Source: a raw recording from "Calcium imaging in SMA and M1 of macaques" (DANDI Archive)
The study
The authors express the calcium indicator GCaMP6f with AAVs, mainly in projection neurons, in deep layers of the supplementary motor area (SMA) or primary motor cortex (M1) of rhesus macaques. They image through an implanted gradient-index lens with a head-mounted one-photon miniscope while the awake animal rests or reaches to touchscreen targets.

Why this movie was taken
It is one of many recordings collected to compare activity at rest and during reaching. Here, M1 of male macaque V, 4 years old, at rest with no task or stimulus. Left: raw fluorescence, mostly out-of-focus glow; GCaMP6f brightens as calcium rises with firing. Right: same field as dF/F, diffuse background removed, above each pixel's 25th percentile, 0 (black) to +1.7% (white), asinh scale; active neurons would be bright spots, fine speckle is noise, and tissue movement can also outline blood vessels or steady spots. 150 frames, 0.2 s apart, 0 to 29.8 s; each averages 2 raw frames (10 Hz), pixels binned 4x4. No motion or bleaching correction; spatial scale not recorded; view may be rotated or mirrored. The excerpt was placed around one randomly chosen event from the authors' table, and may be uneventful.

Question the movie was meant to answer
Which M1 neurons, if any, show calcium changes at rest, when and where, and are any active together or in sequence?

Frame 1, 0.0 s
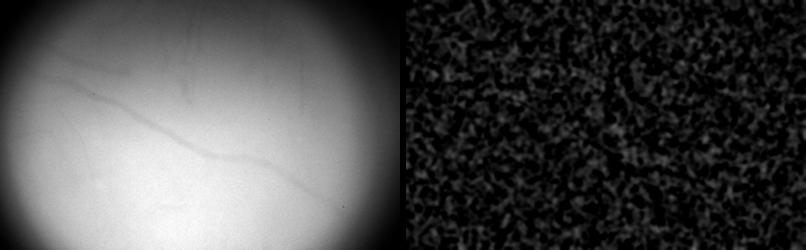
The tissue under the lens is deep primary motor cortex of an awake, resting macaque, where the virus has put GCaMP6f mainly into projection neurons, the cells that carry motor cortical output to the spinal cord, brainstem, striatum and other cortex. When such a neuron fires, voltage-gated channels admit calcium; GCaMP6f binds it and brightens within a fraction of a second, then dims over roughly a second as calcium is pumped out and unbinds. In other recordings, motor cortical neurons keep firing at rest, but isolated spikes often barely move this indicator, so the recording should mainly reveal bursts, and whether neighbouring cells burst together or in sequence.

At the start, no neuron stands out as active. The raw signal is a broad glow, probably pooled from out-of-focus somata, dendrites and axons plus tissue autofluorescence, crossed by a long, thin blood vessel that is dark because haemoglobin absorbs light. The dF/F view holds only weak speckle, with no compact, soma-like spot rising above it, in the close-up or elsewhere. That does not mean the cells are silent: sparse spikes could sit below the noise, and steady firing would be absorbed into each pixel's baseline.

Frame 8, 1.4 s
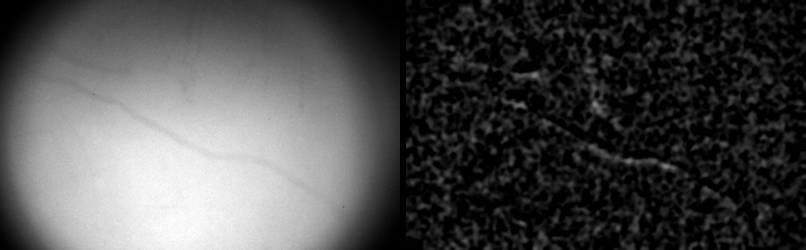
The cortex is shifting slightly under the lens, and no neuron is visibly firing a burst. At 1.0 s the long blood vessel lights up along much of its length, at 1.2 s that outline is gone, and at 1.4 s it returns, now with a dark flank beside the bright one. A shorter vessel nearby shows the same bright-dark pairing, as expected when absorbing vessels move off glowing tissue on one side and onto it on the other. A calcium rise would not follow vessels, and GCaMP6f would not normally dim and recover this fast.

The 0.4 s between outlines would fit brain pulsation with an awake macaque's heartbeat, but two appearances cannot exclude breathing or a small body movement. The compact bright spot at 1.4 s lies by the end of another small vessel, so it is probably displacement too. Fainter patches at 0.2 and 0.4 s do not persist. Any neuronal firing therefore remains undetected, alone or coordinated.

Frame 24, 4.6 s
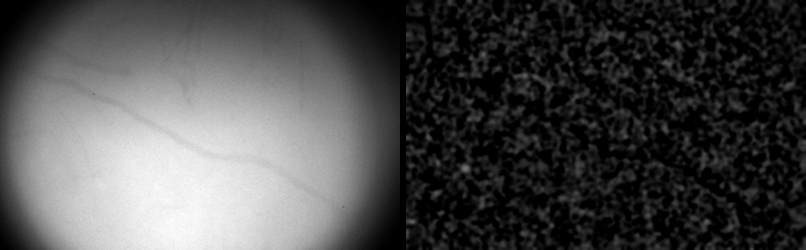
One neuron away from the main vessels may have fired two weak bursts. A faint compact patch stands just above the speckle at 1.8-2.2 s and fades by 2.6 s, and a clearer spot rises at the same place at 4.6 s, while the vessel outlines are weak. Random noise would seldom pick the same soma-sized site twice, 2.8 s apart, so calcium entry reported by GCaMP6f is plausible. The new spot still has to persist and decay.

Meanwhile the cortex moves in two ways at once. The long vessel's outline strengthens and weakens about every 0.4 s, strong at 1.8, 2.2 and 2.6 s and weaker between, as brain pulsation with the heartbeat would produce. That pulse rides on a slower drift that carries the tissue farther to one side by 3.0-4.4 s. The bright and dark flanks stay on the same sides as at 1.4 s. The fainter patch at 4.0 s lies beside a steadily bright cell and comes with strong displacement, so it is probably that cell's shifted edge. No coordinated activity is evident.

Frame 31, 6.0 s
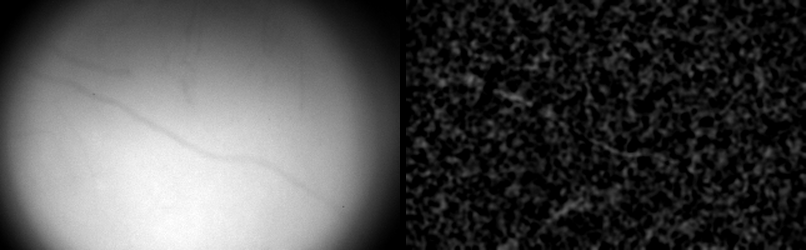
One neuron has a small but now well-supported calcium transient. The compact spot that rose at 4.6 s stays in place and spreads slightly at 4.8 s, fades to a faint patch at 5.0 s and is lost by 5.2 s. It outlasts the strong vessel outline at 4.8 s, and when that outline returns at 5.2 s the spot does not, so displacement alone explains it poorly. A brief burst, with GCaMP6f dimming as calcium is cleared, is the likely cause. The local rise is only about 0.4%, but its recurrence where a fainter patch appeared at 1.8-2.2 s makes noise less likely.

Meanwhile the cortex keeps pulsing, with vessel edges strong at 4.8 and 5.2 s, nearly absent at 5.0 s and weaker by 5.6 s. The alternation favours heartbeat. Beneath it, the tissue drifts back through its middle position and by 6.0 s has begun to move to the other side. The bright streaks along short vessel segments at 6.0 s are elongated and fit that crossing. No second neuron persists, and nothing suggests joint or sequential firing.

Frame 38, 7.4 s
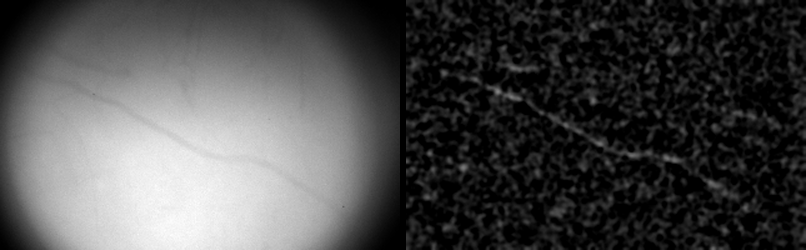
The cortex has swung to the opposite side of its resting position, and one neuron probably brightens again as the interval ends. The long vessel is only faintly outlined at 6.2 s, then strongly at 6.4, 6.8 and 7.2 s, with the bright edge now on the flank that was dark in the first seconds. A bright edge that changes flank means the tissue reversed direction and travelled past the middle. The outline dips at 6.6 and 7.0 s, so fast pulsation, probably cardiac, still rides on this slower swing. Vessel narrowing could not switch the bright edge from one flank to the other.

The oblique structure from 6.0 s leaves a faint patch at 6.2 s and is lost by 6.4 s, too weak and elongated to assign to a soma.

The small spot at 7.4 s, away from the vessel, sits where the spot of 4.6-5.0 s appeared. The tissue was then displaced to the opposite side, so movement should not brighten the same point both times. Another weak burst in that neuron is likely if the spot fades in place. Nothing indicates joint firing.

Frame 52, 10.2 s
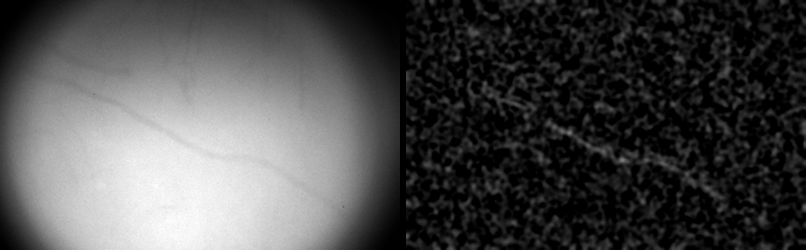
The neuron away from the main vessels has probably fired a third weak burst. Its spot from 7.4 s is dimmer at 7.6 s and gone by 7.8 s. That is brief, but it is the third such rise at this one site, after 1.8-2.2 and 4.6-5.0 s, and the tissue position differed between them. A cell firing a few spikes every 2-3 s is a better explanation than noise, although three events do not make a rhythm.

The cortex stays displaced to its new side through 9.4 s, then swings back through its middle position by about 10 s. The long vessel's outline pulses in 0.2 s steps, stronger at 8.2, 8.6 and 9.0 s than at 8.4 and 8.8 s, so weak moments such as 8.4 s are pulse phases, not relaxation. The paired thin streaks at 10.2 s are what a mid-range position should give: both flanks then lie slightly above their own low levels. They need no focus change or vessel narrowing.

A hooked patch at 9.8 s lies by a faint vessel and does not last to 10.2 s. Joint or sequential firing remains undetected.

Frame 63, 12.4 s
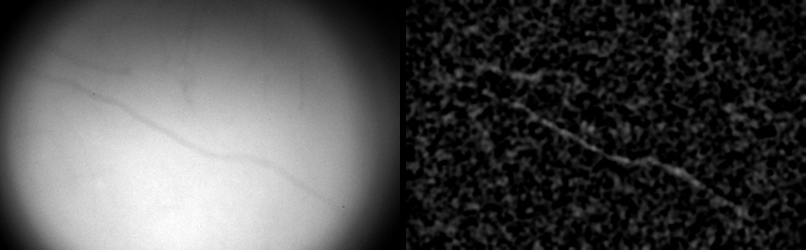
The cortex has swung past its middle position to the side it occupied in the first seconds, with no convincing neuronal burst. The long vessel's bright edge is back on its original flank from 10.6 s and is nearly continuous by 11.2 s, with a dark band alongside at 11.6 and 12.0 s. The tissue has therefore gone out and back across its whole range since about 6 s, slower than breathing usually is, so posture or another slow influence is likelier.

Fast pulsation continues on top. The outline nearly vanishes at 11.8 s, returns at 12.0 s, vanishes at 12.2 s and returns at 12.4 s. This 0.4 s alternation fits the heartbeat and shows that a single faint outline need not mean that the tissue has come to rest.

The short bright bar at 11.0 and 11.2 s could pass for a firing cell, but it sits at the short vessel's end, blurs at 11.6 s and reappears as an elongated streak at 12.4 s, so it is probably that vessel's edge. A faint patch beside the long vessel at 12.4 s is untested. No joint or sequential firing is detectable.

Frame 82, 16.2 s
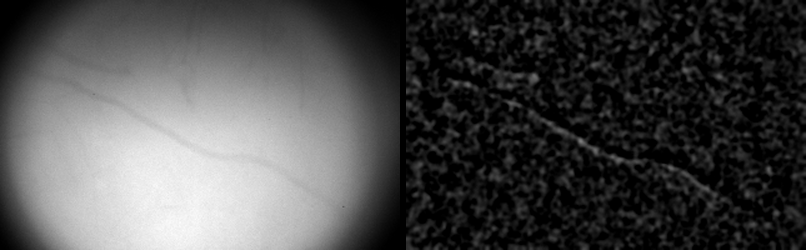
The cortex stays displaced to the same side and moves farther out, with no convincing neuronal burst. The long vessel's outline is clear at 13.8, 14.2 and 14.6 s, nearly lost at 14.4 s, and strong along almost its whole length from 15.0 to 16.0 s. The loss at 14.4 s lasts one 0.2 s step between two well-displaced moments, so it is a phase of the fast pulsation, probably cardiac, and not a slow relaxation. The slow displacement itself deepens from about 15 s, its cause unrecorded.

The compact spot at the short vessel's end at 15.0 s could pass for a soma, but it stretches along the vessel at 15.6 s and rounds up more weakly at 16.2 s, following the displacement. It is probably vessel edge, though a cell beside the vessel cannot be excluded.

A fainter patch below the long vessel appears at 15.6 and 16.0 s and is lost by 16.2 s. It lies against a steadily bright cell, on the side toward which the tissue has shifted, and a patch appeared there under similar displacement at 4.0 s. It is therefore probably that cell displaced, not firing. The patch from 12.4 s did not persist. Joint or sequential firing remains undetected.

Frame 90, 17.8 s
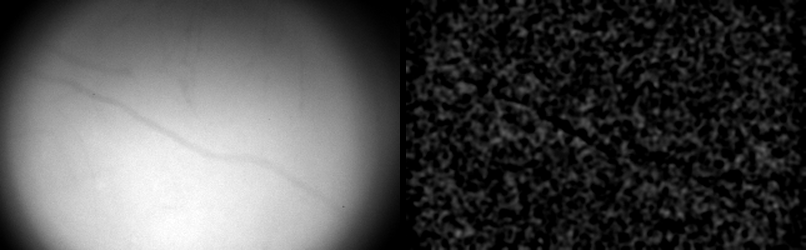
The cortex ends its long displacement and heads back toward the middle, with no convincing neuronal burst yet. The long vessel is outlined almost end to end at 16.4 s and still clearly at 16.8 s, weakens at 17.0 s, returns at 17.2 s with a pronounced dark flank, and is nearly gone by 17.6 and 17.8 s. The brief dips fit fast pulsation, while the loss after 17.2 s is a genuine slow return from the displacement held since about 10.6 s. It is among the quickest slow movements so far, which could mean a small change in posture.

At 17.8 s the raw glow of the whole field starts to rise, too broadly to belong to one cell. This may be out-of-focus neuronal calcium or an optical effect of movement or blood; one time point cannot tell.

The compact spot at 17.2 s lies by the end of a small vessel, much like the one at 1.4 s, and disappears as the cortex relaxes, so it is probably displacement. The spot at 17.6 s is more neuron-like, sitting away from the long vessel, but it is lost by 17.8 s. GCaMP6f would usually dim more gradually after a burst, so noise is likelier. No joint or sequential firing is detectable.

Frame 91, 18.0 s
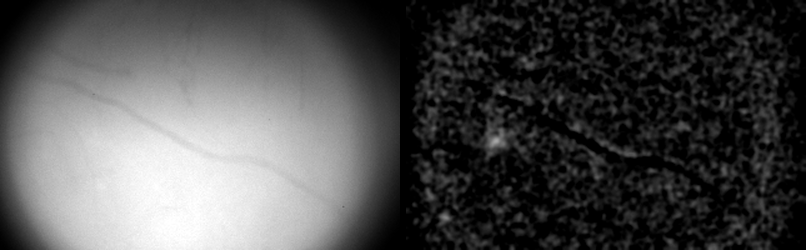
One neuron below the long vessel has probably begun a burst, just as the whole field brightens. From at most a slight rise at 17.8 s, its compact bright core with a diffuse halo stands clearly above the speckle by 18.0 s. A rise this fast fits calcium entering during a few closely spaced spikes. The halo probably combines scattered light with signal from dendrites or nearby neuropil, which this one-photon view cannot separate.

The raw glow rises in the same step by roughly 2-3% of its level at 17.4 s, almost evenly across the field and more than at any earlier moment. Synchronous calcium entry in many out-of-focus cells and processes is one explanation. The cortex also moves quickly, the long vessel now a dark band with a thin bright edge, so a small body movement may have occurred. Blood-related changes in absorption could contribute: in running mice even calcium-insensitive GFP brightens by about 1% (PMC12119086). The compact cell rises beyond that shared change, and stronger displacement before produced no such spot.

Persistence and gradual dimming would favour firing. A smaller, weaker spot appears farther from the vessel, near the dim rim, at the same moment and is untested.

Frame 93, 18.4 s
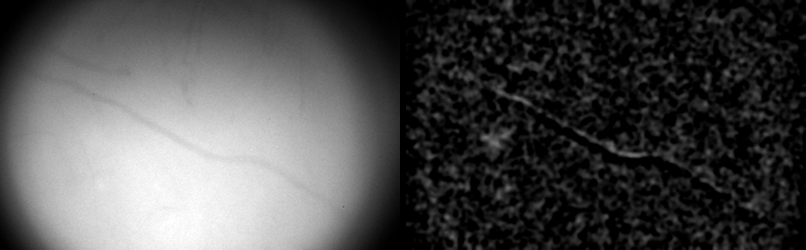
The neuron below the long vessel has very probably fired a brief burst, and its calcium is now falling. Its bright core stays in place at 18.2 s, then dims by 18.4 s to a broader, irregular patch still above the speckle. A rapid rise followed by a graded decline fits GCaMP6f releasing calcium as the cell pumps it out. Displacement explains this poorly: the vessel outline almost vanishes at 18.2 s while the cell stays bright, then returns strongly at 18.4 s as the cell dims.

The whole-field glow holds its peak at 18.2 s and drops by 18.4 s, more like a brief population or movement-linked event than a lasting change in illumination. The remaining arms around the cell could be dendrites or neuropil, but noise and scatter can look similar.

At 18.4 s weak signal begins at two other places, at the field's edge and at the steadily bright cell farther below the vessel. Both are near noise, but if they last, the first cell did not act alone. The smaller spot of 18.0 s is much weaker at 18.2 s and lost by 18.4 s, too brief to claim as a neuron.

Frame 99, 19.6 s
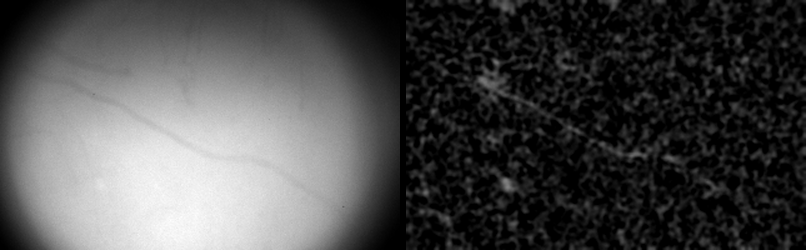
Several cells are now active together, joining within about 0.8 s of the first burst. The first cell's patch falls to about half by 18.6 s and then fades slowly, still faintly present at 19.6 s, which strengthens the case for a GCaMP6f transient.

The steadily bright cell farther below the vessel, faint at 18.4 s, is distinct from 18.8 s and strongest at about 19.6 s. The field-edge source, also begun at 18.4 s, keeps growing. Movement explains neither well: at about 7-9 s the tissue was displaced as far to the same side without such spots. Rising for a second fits repeated spikes whose GCaMP6f signals add up. The edge source is cut off, so its shape cannot identify a soma.

A diffuse patch beside the upper end of the long vessel rises between 18.6 and 18.8 s and stays through 19.6 s, even as the outline thins, so it is probably an out-of-focus cell or group.

These onsets cluster around the whole-field brightening at 18.0 s, as expected if a common input or a small movement recruited the local network. The order is first cell, then edge and lower cell, then upper source, but it is seen once. The glow has already sunk below its level before the event.

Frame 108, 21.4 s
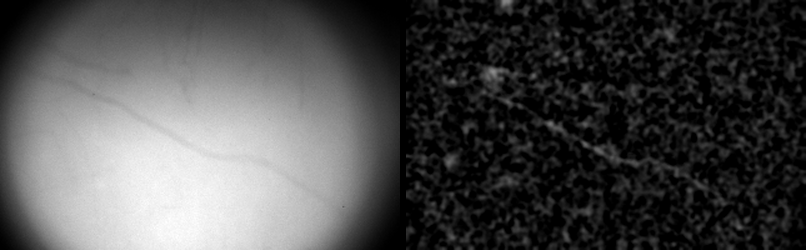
Three sources recruited after the first burst are still active together. The diffuse patch beside the upper end of the long vessel wavers but remains above the speckle through 21.4 s, about 2.6 s after it appeared, and survives at 20.0, 20.8 and 21.2 s, when the vessel outline is weak or absent. Lasting longer than a single brief GCaMP6f transient suggests repeated spikes, or several overlapping neurons or neuropil.

The steadily bright cell below the vessel peaked near 19.6 s and is now declining unevenly: clear at 20.4 and 21.2 s, weak at 20.8 and 21.4 s. Pulsation and noise probably cause the flicker, but the tissue passed through the same positions before 18 s without this signal, so firing is the better explanation for the episode. The field-edge source is strongest at 19.8-20.6 s and remains bright, probably a cell or group partly outside the view.

Meanwhile the whole-field glow reaches a low at about 20.2 s, slightly below its level before 18 s, and recovers by 21.4 s. Extra blood volume after activity, absorbing more light, could cause such a dip, but movement or focus could too. A small spot at 21.4 s, well away from the vessel, is untested.

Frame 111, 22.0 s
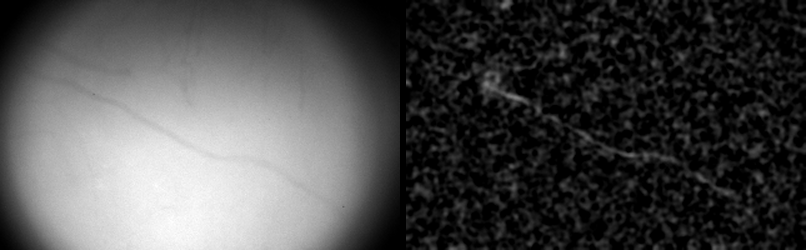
The cell or small group beside the upper end of the long vessel probably still holds raised calcium, now 3.2 s after its patch appeared, while its two companions decline. The upper patch stays in place at 21.6 s, when the vessel outline is faint and broken, so it is not simply the vessel's edge. With no steady decline, continued spiking or overlapping sources fit better than one brief burst. At 21.8 s it looks split and at 22.0 s ring-like. GCaMP6f is largely excluded from nuclei, but a ring this close to noise, touching a bright vessel edge, is weak evidence for a soma.

The steadily bright cell below the vessel has sunk close to the speckle by 22.0 s, and the field-edge source fades unevenly from its earlier peak. Its dip at 21.6 s and rebound at 21.8 s are noise- or pulse-sized changes on a slow fall, as expected when spiking stops and calcium is cleared.

The cortex stays near the middle of its range, pulsing only slightly, so the fall of these two sources is not a large shift of the tissue. The untested spot from 21.4 s is gone by 21.6 s. No new joint onset is evident.

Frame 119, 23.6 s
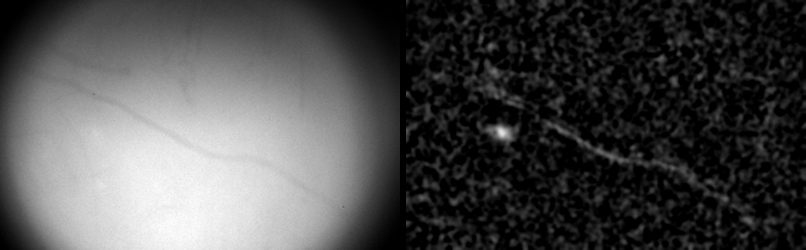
A neuron just below the upper stretch of the long vessel has very probably begun a burst. The cell is undetectable through 23.0 s, shows a small, weak spot at 23.4 s, then brightens sharply in place by 23.6 s into a compact core with a short, diffuse flank. This build-up fits one or a few spikes followed by more, with GCaMP6f signal accumulating as calcium enters; burst onset late in the 23.4 s sample would look similar. The vessel outline strengthens in the same step, but a comparable outline at 22.6 s brought no such spot, so displacement is an unlikely cause. Gradual dimming would confirm it.

This is probably not the neuron that fired at 18.0 s. The new core is centred about one spot-width away from that one, more than ten times the tissue's displacement between the two moments, and the earlier site stays dark now. Two neighbouring cells are the simplest reading, although different parts of one cell cannot be excluded.

The patch beside the vessel's upper end weakens unevenly but has not gone. The new burst starts without it and without a whole-field brightening, so the two show no shared onset.

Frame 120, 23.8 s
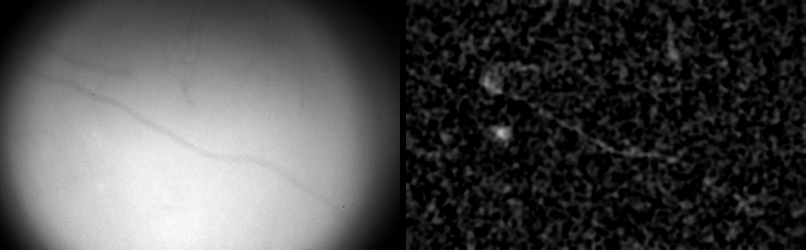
The neuron below the long vessel is still loaded with calcium and has probably just passed its peak. Its core holds its place at 23.8 s, slightly dimmer and with a smaller flank, while the vessel outline thins and loses its lower stretch. A cell that stays bright as the displacement relaxes is much better explained by firing than by movement, and this first small drop fits GCaMP6f beginning to release calcium, although one step is too short to establish a decay.

The patch beside the vessel's upper end brightens again in the same step. Renewed spikes there are possible, and would make the two sources active together, but the patch rose as the tissue shifted and has wavered before, so movement or focus may contribute. It shows overlap, not a shared onset.

A new elongated streak far from both is vessel-like in shape and probably reflects the same shift.

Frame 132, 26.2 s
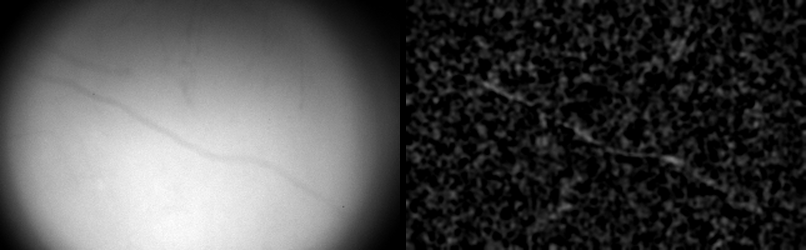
The neuron below the long vessel has cleared most of its calcium, which makes a brief burst the best explanation for its signal. Its bright core collapses to a weak, broken patch by 24.2 s, lingers near the speckle at 24.6 and 25.0 s, and is lost by 25.8 s. A steep fall with a faint tail, about 2 s from first appearance to loss, fits spiking that stopped near 23.6-23.8 s, followed by calcium extrusion and unbinding from GCaMP6f. The cell fades while the vessel outline stays strong through 25.0 s, so the two do not change together.

The source beside the vessel's upper end declines more slowly: still a patch at 24.6 and 25.0 s, it is faint at 25.8 s, when little vessel outline remains, and by 26.2 s only an edge-like streak is distinct. Its activity has probably subsided, but it outlasted the neuron's burst, so the two overlapped without ending together.

The cortex relaxes at 25.8 s and shifts again by 26.2 s; the bright spot on the vessel's bend is probably displacement. A faint patch well below the vessel at 26.2 s is untested.

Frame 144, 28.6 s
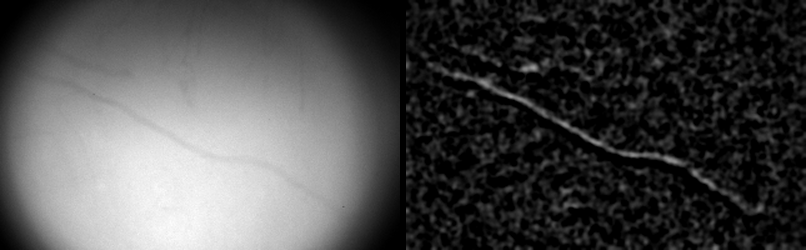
The cortex swings into one of its strongest displacements so far, and no neuron shows a convincing new burst. The long vessel is outlined at every moment shown from 26.6 s, slightly thinner at 27.8 s, then brighter and nearly continuous by 28.2 and 28.6 s, with a dark band alongside. This build-up over about 2 s fits a slow shift from posture or breathing, with faster pulsation probably on top.

The source beside the vessel's upper end shows a diffuse patch at 26.6 s, but only the vessel edge is distinct there by 27.0 s, so renewed spiking is unsupported. The neuron that burst at 23.6 s shows no detectable return.

The compact bar at 28.2 and 28.6 s could pass for a soma, but it lies at the short vessel's end and strengthens with the displacement, as at 15.0 s, so it is probably vessel edge. The spot above the long vessel at 26.6 s is gone by 27.0 s, and faint patches well below it come and go. No joint or sequential firing is detectable.

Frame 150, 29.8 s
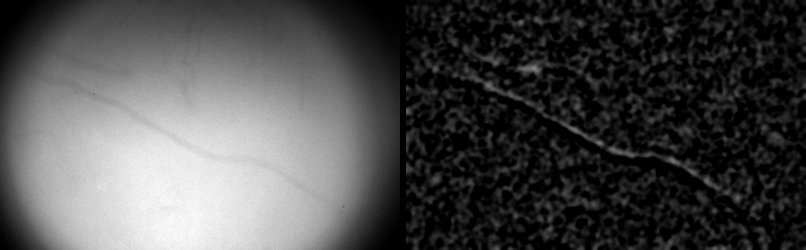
The cortex stays displaced to the end of the recording, pulsing quickly on top of that shift, and no neuron shows a convincing burst. The long vessel's outline is strong at 28.6, 29.0 and 29.4 s and weaker at 28.8, 29.2 and 29.6 s, and the short vessel's edge is also clearer at the strong moments. Over the recording this pulse measures about 2.25 per second, near the sampling limit, so the true rate could be about 135 or 165 per minute. Either is plausible for a macaque's heart. At 29.8 s the bright edge is thin beside a broad dark band, so the tissue has not returned to rest. Faint patches below the vessel at 29.0 and 29.2 s do not persist.

Over the whole movie, the best-supported activity is two brief bursts, near 18.0 and 23.6 s, in what are probably two neighbouring cells. The first came with a brief whole-field brightening and was joined within 0.8 s by three longer-lasting sources, at the field's edge, in a steadily bright cell below the vessel and beside the vessel's upper end. Another neuron probably fired weakly at 1.8, 4.6 and 7.4 s. No sequence repeats, and weaker firing would go undetected.

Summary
Projection neurons in deep M1 admit calcium when they spike. GCaMP6f reports bursts as fast brightening, then dimming as calcium is cleared; sparse spikes or steady firing could go unseen. In the first 8 s one neuron away from the vessels probably fired weakly at 1.8-2.2, 4.6-5.0 and 7.4-7.6 s. The main event came at 18.0 s: the whole field's glow rose by roughly 2-3% and fell within about 1.5 s, while a compact source below the long vessel brightened and then faded over about 2 s. A field-edge source and a steadily bright cell farther below the vessel rose from 18.4 s, and a diffuse source beside the vessel's upper end from 18.8 s; these stayed raised for several seconds. At 23.4-23.6 s a second compact source, about one spot-width from the first, built up and was lost by 25.8 s. Throughout, the cortex swung slowly from one side of its resting position to the other, over many seconds, with a fast pulse, probably cardiac, on top.

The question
Yes, in part. Brief bursts at rest are well supported at 18.0 and 23.6 s, most likely in two neighbouring neurons. The neuron that rose three times before 8 s is weaker but recurred at one site under different tissue positions, and the same site is active in a reaching-session recording from this monkey. Around 18-19 s at least four sources were active together, their onsets spread over 0.8 s beside the whole-field rise: first burst, then edge and lower cell, then upper source. Similar tissue displacement earlier did not produce these signals. That order occurred once, so no repeated sequence is shown, and the second burst came alone, while the upper source was still raised. The small spot at 18.0 s had faded by 18.4 s and remains unproven.

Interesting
The whole-field rise may be population calcium, from many out-of-focus cells and neuropil. It coincided with a quick shift of the tissue, and larger rises recur every few seconds in a reaching-session recording from the same monkey, so a small unrecorded movement at 18 s is possible. In macaques at rest, spontaneous movement generally raises motor cortical firing (PMC8271144). But blood or movement can mimic such a signal: GFP alone rises about 1% at locomotion onset in mice (PMC12119086). Video or muscle recordings and a calcium-insensitive channel would separate these.

The two bursts arose about one spot-width apart, more than ten times the tissue's displacement between them, so I favour two neighbours over one cell firing twice; soma and dendrite of one cell remain possible. Two-photon imaging would decide.

The pulse, measured near 2.25 per second, could be about 135 or 165 beats per minute because sampling is slow. The slow swings, near 0.1 per second, are slower than breathing usually is; posture or vascular tone are candidates. Unaveraged 10 Hz frames with pulse, respiration and accelerometer records would test this.

